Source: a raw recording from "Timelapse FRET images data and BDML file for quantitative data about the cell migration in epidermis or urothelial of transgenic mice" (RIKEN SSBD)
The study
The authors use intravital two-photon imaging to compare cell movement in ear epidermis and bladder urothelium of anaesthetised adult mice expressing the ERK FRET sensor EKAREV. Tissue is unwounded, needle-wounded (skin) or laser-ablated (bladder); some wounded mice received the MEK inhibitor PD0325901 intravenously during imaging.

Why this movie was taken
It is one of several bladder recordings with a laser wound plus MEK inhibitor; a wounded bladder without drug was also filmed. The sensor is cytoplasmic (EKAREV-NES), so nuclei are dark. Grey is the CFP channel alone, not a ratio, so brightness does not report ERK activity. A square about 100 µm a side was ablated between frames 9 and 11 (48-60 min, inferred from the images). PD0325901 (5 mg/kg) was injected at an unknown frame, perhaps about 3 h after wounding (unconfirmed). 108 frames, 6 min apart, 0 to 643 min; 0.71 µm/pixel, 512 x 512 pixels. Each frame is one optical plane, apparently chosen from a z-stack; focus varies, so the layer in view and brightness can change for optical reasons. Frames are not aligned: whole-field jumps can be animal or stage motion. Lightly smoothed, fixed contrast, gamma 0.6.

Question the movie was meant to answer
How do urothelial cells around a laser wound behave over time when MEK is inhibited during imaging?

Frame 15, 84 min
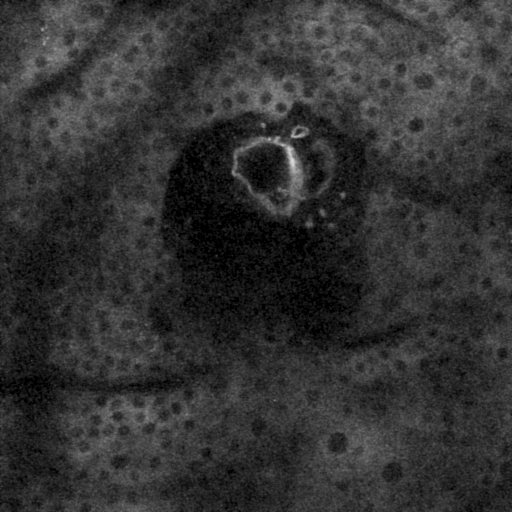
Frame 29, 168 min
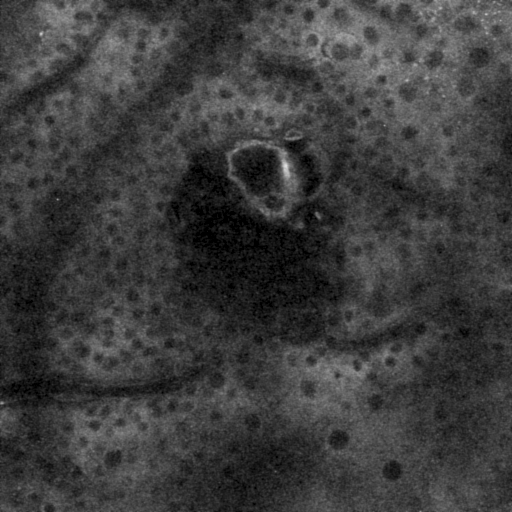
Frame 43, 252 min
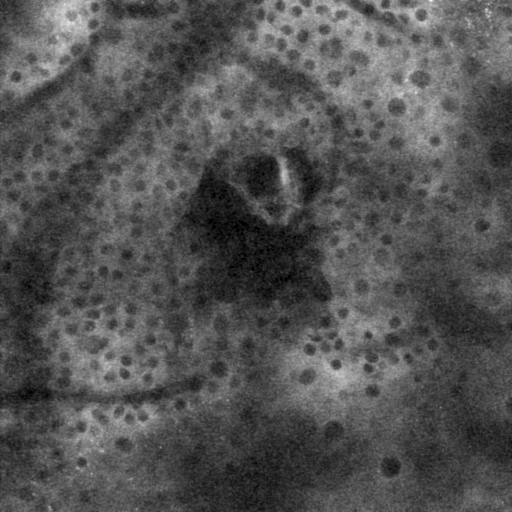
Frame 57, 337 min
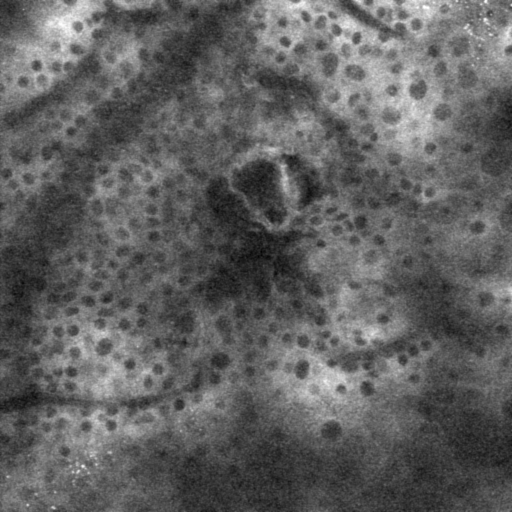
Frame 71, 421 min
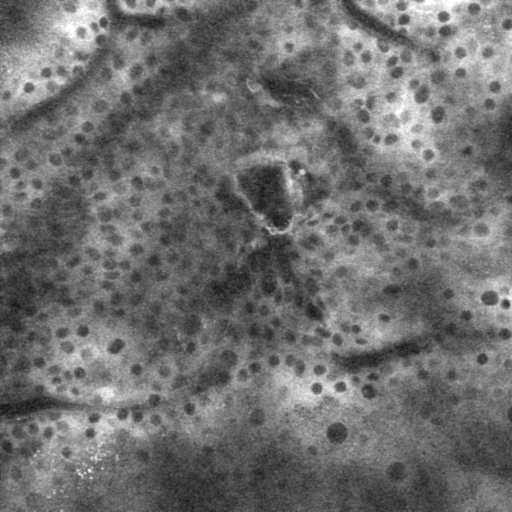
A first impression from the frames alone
Lopsided closure may reflect different mobility of cell layers rather than direction. Seen: the widely spaced large nuclei below the wound barely gain on it and roughly keep their pairing for the whole movie, whereas small crowded nuclei on the flanks travel far. The notes read this as a directional asymmetry, but the slow side was judged largely from probable umbrella cells and the fast sides from probable basal or intermediate cells. Inference: small cells may slide beneath a less mobile luminal layer, so layer and direction are confounded.

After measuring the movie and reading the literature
Large nuclei do not explain lopsided wound closure
Below a laser wound in a mouse bladder, two large nuclei move inward slowly, but small nuclei near them move almost equally little, so the uneven closure is not explained by having watched large nuclei there, although large nuclei elsewhere may lag somewhat.

The bladder lining is layered: small basal and intermediate cells under large umbrella cells facing the urine. The first reader saw two large nuclei below the wound that hardly advanced while small nuclei on the flanks travelled far, and suggested that layer, not direction, sets speed. The decisive test, depth-resolved tracking with a layer marker, cannot be run on single planes of one channel. What follows tests a narrower question: does nuclear size account for the asymmetry?

The observation is partly right. The two large nuclei approached the scar by about 26 and 17 um in nine hours and moved apart from 43.8 to 52.4 um. Small flank nuclei moved at 8-10 um/h early on. But that comparison changes place and size together.

With size held constant the early asymmetry remains: small nuclei alone moved at 5.7 um/h below, 9.7 left, 8.1 right and 6.8 above in frames 13-41, 95-165 um from the wound. It is neither uniform nor lasting: farther out below equals left, and in frames 71-108 the lower side is fastest. With place held constant the difference nearly vanishes for the pair itself: 13.2 and 14.3 um against 14.2 and 15.0 um for local small nuclei. Early neighbours there number only 3-8 per step and about a third of the time was not usable.

This does not show that layers move equally. Large nuclei at lower left and upper right gained 24.6, 27.7 and 13.7 um where small neighbours gained 36.1, 29.7 and 20.7, so all 5 of 5 named nuclei trail, jointly at 81%. None is static. Across four movies 11 of 20 large tracks trail, with mean -0.29 +/- 0.60 um/h, but the mean conceals a split: 7 of 9 trail in MEKi movies, 4 of 11 in the no-drug movie. A partial, perhaps drug-dependent lag stays open; it was noticed afterwards, with few animals and possible double counting.

Could the data handling produce the result? Frames are single selected planes with changing focus and large jitter. Scar drift may create part of the directional pattern, though not left and right together exceeding above and below. Mixed depths among neighbours could hide a real layer difference. Subtracting local flow removes drift but not that.

The nearest paper opened is PMC7723264, where skin basal cells migrate and suprabasal cells stay put. The source paper was not found. The proposed explanation of the asymmetry is not supported; its cause is untested.

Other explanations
1. A less mobile luminal layer explains the asymmetry (first reader): about 10%. Against: points a and b above.
2. A partial lag of large nuclei exists but is not the cause of the asymmetry: about 40%. For: 5 of 5 named nuclei in the main movie, 7 of 9 strictly filtered MEKi tracks, lower-left nucleus 3.2 um/h below local flow, 5th percentile. Against: 7 of 11 no-drug tracks run ahead; other large tracks in the main movie run ahead in frames 41-71 (e.g. one at the 98th percentile, fitted without the strict filter); the pair exceeds neighbours in some windows.
3. Scar drift in the reference frame: about 35% for part of the asymmetry. A pure shift cannot make below and above (mean about 6.2) slower than left and right (mean about 8.9), but could make below differ from above.
4. Folds, attachment or wound geometry cause the anisotropy: plausible, untested.
5. Changing focus: selects which nuclei can be followed and may mix depths among neighbours; it could hide a true layer difference. Not excluded.

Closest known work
PMC7723264 (opened, selected passages), the nearest: intravital imaging of scratched mouse back skin; basal keratinocytes migrate, suprabasal cells stay in place. Same question; different tissue and wound. Here none of the 5 named large nuclei was static. What is left as new is only that contrast, and it is weak because layer is inferred.
PMC5112504 (opened, selected passages): EKAREV mouse bladder; umbrella, intermediate and basal cells told apart by location and nuclear size. Supports the size criterion; no wound migration in the passages read.
PMC6335595 (not opened, abstract only): corneal wounds first heal by basal cell migration.
PMC8548211 (opened, no match for urothelium).

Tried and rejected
Size classes without a shape filter gave 32 large tracks, many of them pieces of dark folds (gallery). That table did show a difference below the wound at 160-200 um, 0.6 (n=4) vs 4.4 um/h (n=25), but no difference at 80-160 um; not relied on because of fold contamination. Whole-track comparison there had the pair ahead of neighbours (2.9 vs 2.2; 2.3 vs 1.3). Roundness and contrast filters followed; they leave one large nucleus in the main movie's fast set, so the main-movie conclusion rests on five named nuclei chosen from the earlier track list. Global phase correlation rejected as reference because converging flow biases it; scar template tracking used; its correlation fell to 0.12 at worst in one MEKi movie. Two runs gave no output; the no-drug movie was tracked in two halves, so some of its 11 nuclei may be counted twice. No artificial immobile nucleus was inserted as a positive control; the expected effect of a static layer (about -6 um/h) is taken from local flow.

